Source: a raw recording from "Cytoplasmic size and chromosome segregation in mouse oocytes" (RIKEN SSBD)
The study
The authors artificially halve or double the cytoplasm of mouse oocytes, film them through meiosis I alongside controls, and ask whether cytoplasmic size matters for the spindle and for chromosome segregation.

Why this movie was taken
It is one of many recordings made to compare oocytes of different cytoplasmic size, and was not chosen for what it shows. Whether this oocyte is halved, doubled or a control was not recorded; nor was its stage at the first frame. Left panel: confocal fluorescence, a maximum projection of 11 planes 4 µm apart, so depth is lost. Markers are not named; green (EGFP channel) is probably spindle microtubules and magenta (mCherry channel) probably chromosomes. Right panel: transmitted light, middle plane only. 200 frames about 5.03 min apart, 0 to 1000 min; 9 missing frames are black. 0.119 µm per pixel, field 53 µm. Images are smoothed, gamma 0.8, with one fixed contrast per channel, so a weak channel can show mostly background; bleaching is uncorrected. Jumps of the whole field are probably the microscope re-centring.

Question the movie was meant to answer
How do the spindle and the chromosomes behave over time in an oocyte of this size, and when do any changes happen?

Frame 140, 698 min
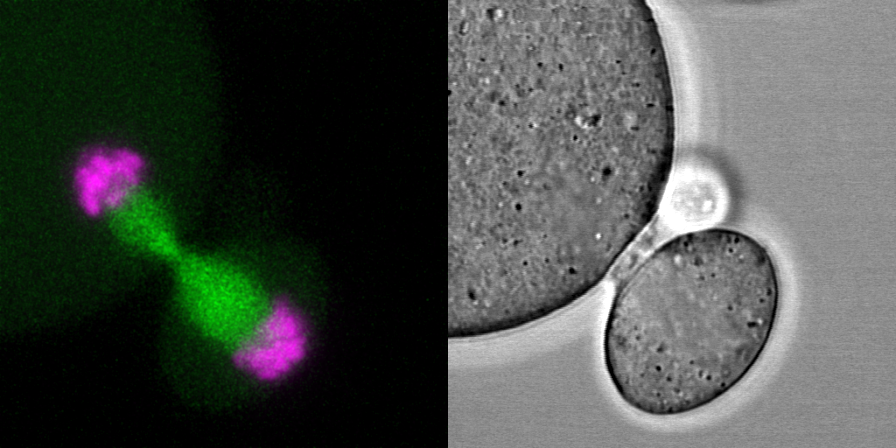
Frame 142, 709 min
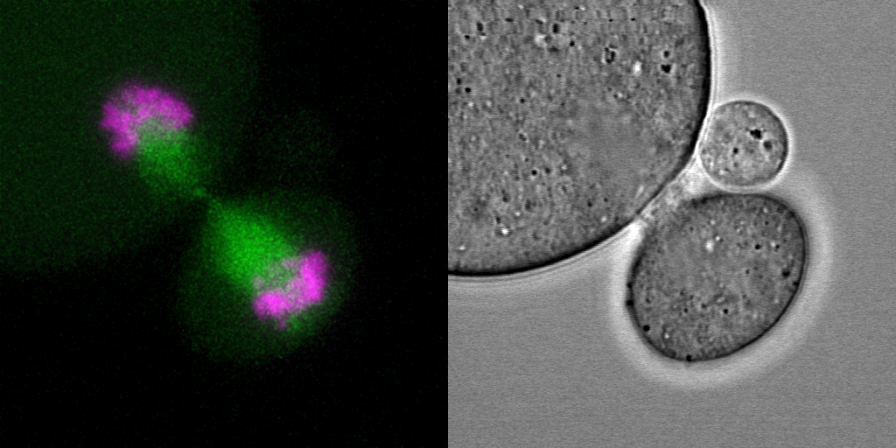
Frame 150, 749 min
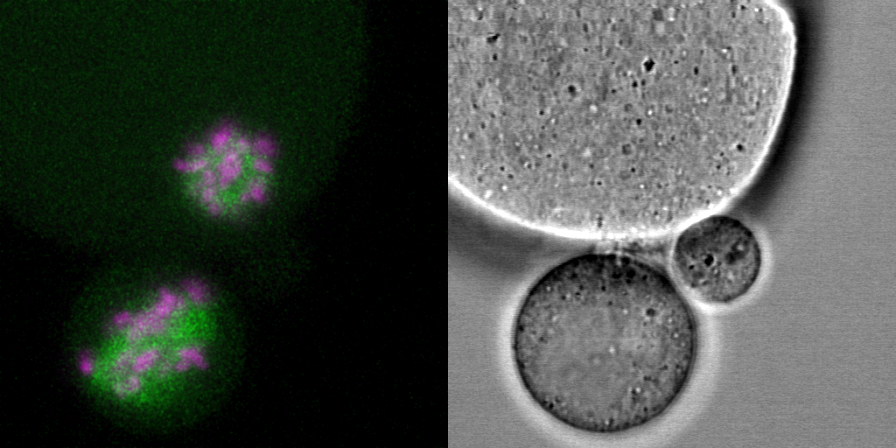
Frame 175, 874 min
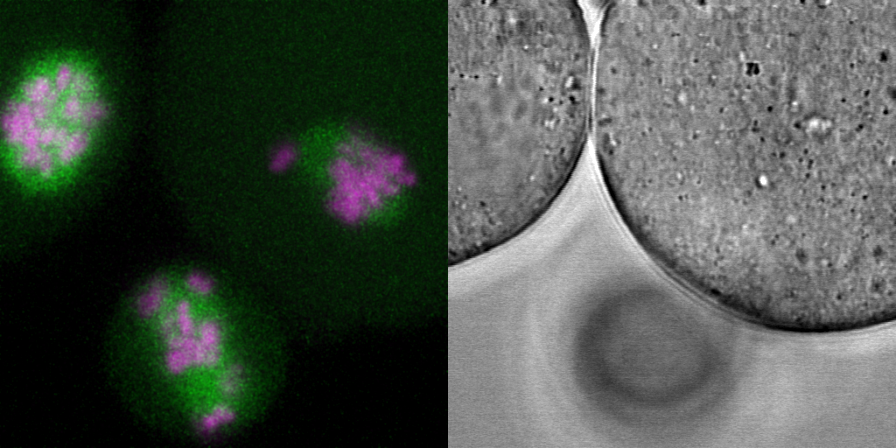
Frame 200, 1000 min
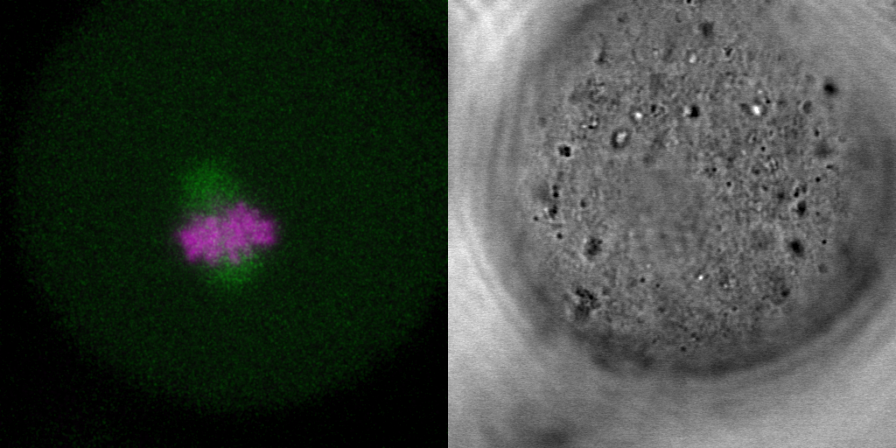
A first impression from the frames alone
The polar body's spindle is as long as or longer than the oocyte's meiosis II spindle, despite having about one-twentieth of the volume. Seen: the polar body, about 21-22 µm across, builds a microtubule array that nearly fills it. Its chromosomes span about 17-20 µm (749, 874-884, 960 min). The oocyte's own metaphase II spindle projects at about 16-17 µm (980 min) in a cell about 53 µm across. Known: in many early embryos and extracts, spindle length falls with cytoplasmic volume once volume is small. Inference: both compartments inherit the same cytoplasm and a similar chromosome set, so they form an accidental internal size test, and simple volume scaling fails in it. The polar body may hold excess spindle material inherited from the midzone. Its spindle may also be stretched because it is not properly balanced or focused, with the membrane setting its limit. Tilt in the oocyte could hide some length, and the spindle states differ (scattered versus aligned).

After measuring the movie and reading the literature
Polar body's spindle matches the egg's in length
In one mouse egg, the tiny first polar body, with about one-fifteenth of the egg's volume, held a two-ended spindle that looked about as long as the egg's own (17-18 micrometres each, measured in flattened images).

The test that would settle this, 3D pole-to-pole length, cannot be run: depth is lost and poles are unmarked. What follows is one measurable sister pair out of three, in four movies.

When a mouse oocyte finishes meiosis I it discards half its chromosomes in a polar body. Here that cell kept a spindle for about four hours after the final cut, so two cells of very different size held spindles made from the same cytoplasm.

Seen. The polar body is 22 µm wide and the oocyte 54 µm, about 15-fold in volume rather than 20. In side views the polar body array is a two-ended barrel. Its 90th-percentile projected length is 17.8 µm; the oocyte's meiosis II spindle gives 17.2 µm. Over 31 paired frames the mean difference is 0.15 µm and the polar body is longer in 45%. 'As long as' holds in projection; 'longer' rests on 0.5-0.9 µm that blur and coarse z spacing could supply. The early lead (frames 150-159) coincides with a near end-on oocyte spindle, and later paired differences are slightly negative. The polar body's late median, 14.9 µm, is below the oocyte's final 17.0 µm. Its long chromosome span is scatter. The same method gives about 20.5 µm for this oocyte's meiosis I spindle, so it detects a 3 µm change.

Projection could mislead: tilt shortens either spindle, and the polar body drifts out of the stack by frame 194. Tumbling and the 90th percentile reduce this risk but do not remove it.

Meaning. Length proportional to cell diameter would give about 7 µm and is excluded for this pair. But opened mouse papers already report weak dependence of spindle length on volume (PMC4757572) or none (PMC4728387). So 'volume scaling fails' is right only against a simple proportional rule.

Untested. A membrane ceiling is suggested by a spindle at about 0.8 of the polar body's diameter here, and by L40, where polar bodies about 28 µm wide, beside a neighbouring oocyte, give 20-24 µm in 7 of 10 measurements. L8 and L26 lean the same way (9 of 12 and 6 of 7 frames) but measure the cell outline. Midzone surplus is plausible: the polar body side carries about twice the green before the cut and again later, but the oocyte's signal nearly catches up in between, and projections do not give mass.

Only the source abstract was readable; it does not mention polar body spindles. Searches covered open abstracts only.

Judgement: real projected near-equality in one pair, a new instance of known weak scaling.

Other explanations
1. Inherited midzone surplus enlarges the PB spindle. For: just before the final cut the PB side has 1.9-2.2 times the oocyte side's projected green (frames 136-142), and later about twice (10,400 v 5,200). Against: the ratio is 1.6 at frame 143; the oocyte signal rises to about 9,000 at frames 146-148, near the PB's, before falling; more signal gave no clear extra length; projection is not mass. Cause untested; about 20%, may coexist.
2. Projection or tilt hides a longer oocyte spindle. For: in frames 150-159 the oocyte spindle measures 11-14 µm, near end-on, making the early PB lead. Against: it plateaus at 16-17.5 µm in frames 194-200 with clear plate and axis. Oocyte longer by over 15% in 3D: about 20%.
3. Brightness: relative thresholds of 30/40/50% all give near-equality; may explain the residual 0.5-0.9 µm.
4. Unbalanced PB spindle stretched to the membrane. For: scattered chromosomes, blunt ends, some chromosomes at or past the ends. Against: the 90th percentile is steady (18.3, 17.6, 17.8 µm) over 3.6 h. Not separable from a membrane ceiling here.
5. Dying PB or diffuse marker. Not L46 while in focus (sharp barrel), though falling PB green from frame 186 may be the stack edge or decline. Applies to L8, whose PB loses its spindle by frame 143 and green by 154.

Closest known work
Nearest opened: PMC4757572 (Novakova 2016), mouse 2-cell blastomeres: 32 µm spindles rise to only about 41 µm at triple volume; it cites earlier work that spindles shrink more slowly than cells and did not shorten after cytoplasm removal. Same: weak dependence of length on volume. Differs: mitosis, larger cells, no polar body. Left as new: one projected sister comparison in meiosis II at about 15-fold volume difference.
PMC4728387 (opened): mouse/pig germinal vesicle exchange; meiotic spindle size follows ooplasm components, not volume. Same: volume alone does not set size. Differs: fixed whole oocytes, two species.
PMC12800424 (opened, passages): DNA-to-cytoplasm ratio in mouse embryos; no spindle length comparison in the passages read.
PMC12457643 (opened, passages): same laboratory; used for source and likely markers (EGFP-Map4, H2B-mCherry).
PMC3179692 (opened): no match for first polar body.
PMC4094345 and PMC4004590 (Xenopus scaling; tried, not available; known from citations): spindle length changes with cytoplasmic volume.
The searches (15, 16, 18-20, 24-26, 28, 29) returned no polar body versus sister oocyte spindle length comparison; titles and abstracts of open papers only.

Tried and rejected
- Chromosome span as a proxy for spindle length: it follows alignment state.
- First segmentation used a ring background; replaced by per-cell cytoplasm background. A bright neighbouring spindle contaminated the oocyte summary in a check and was excluded in a check.
- Single-frame comparison: both spindles tumble; PB projections range 11-19 µm.
- Midzone cut in frames 130-134: cut fell on the search limit and the signal saturated; the ratios of 10-18 there are not used.
- L8 and L26 as firm repeats: PB outline measured, not a spindle. L40 as a repeat: no sister.
- Positive control: this oocyte's own meiosis I spindle measures 18.7-21.6 µm (median about 20.5), so the method sees a 3 µm difference.
- Not run: 3D pole-to-pole length, pole markers, volume series across halved, control and doubled oocytes; the data here cannot give them.

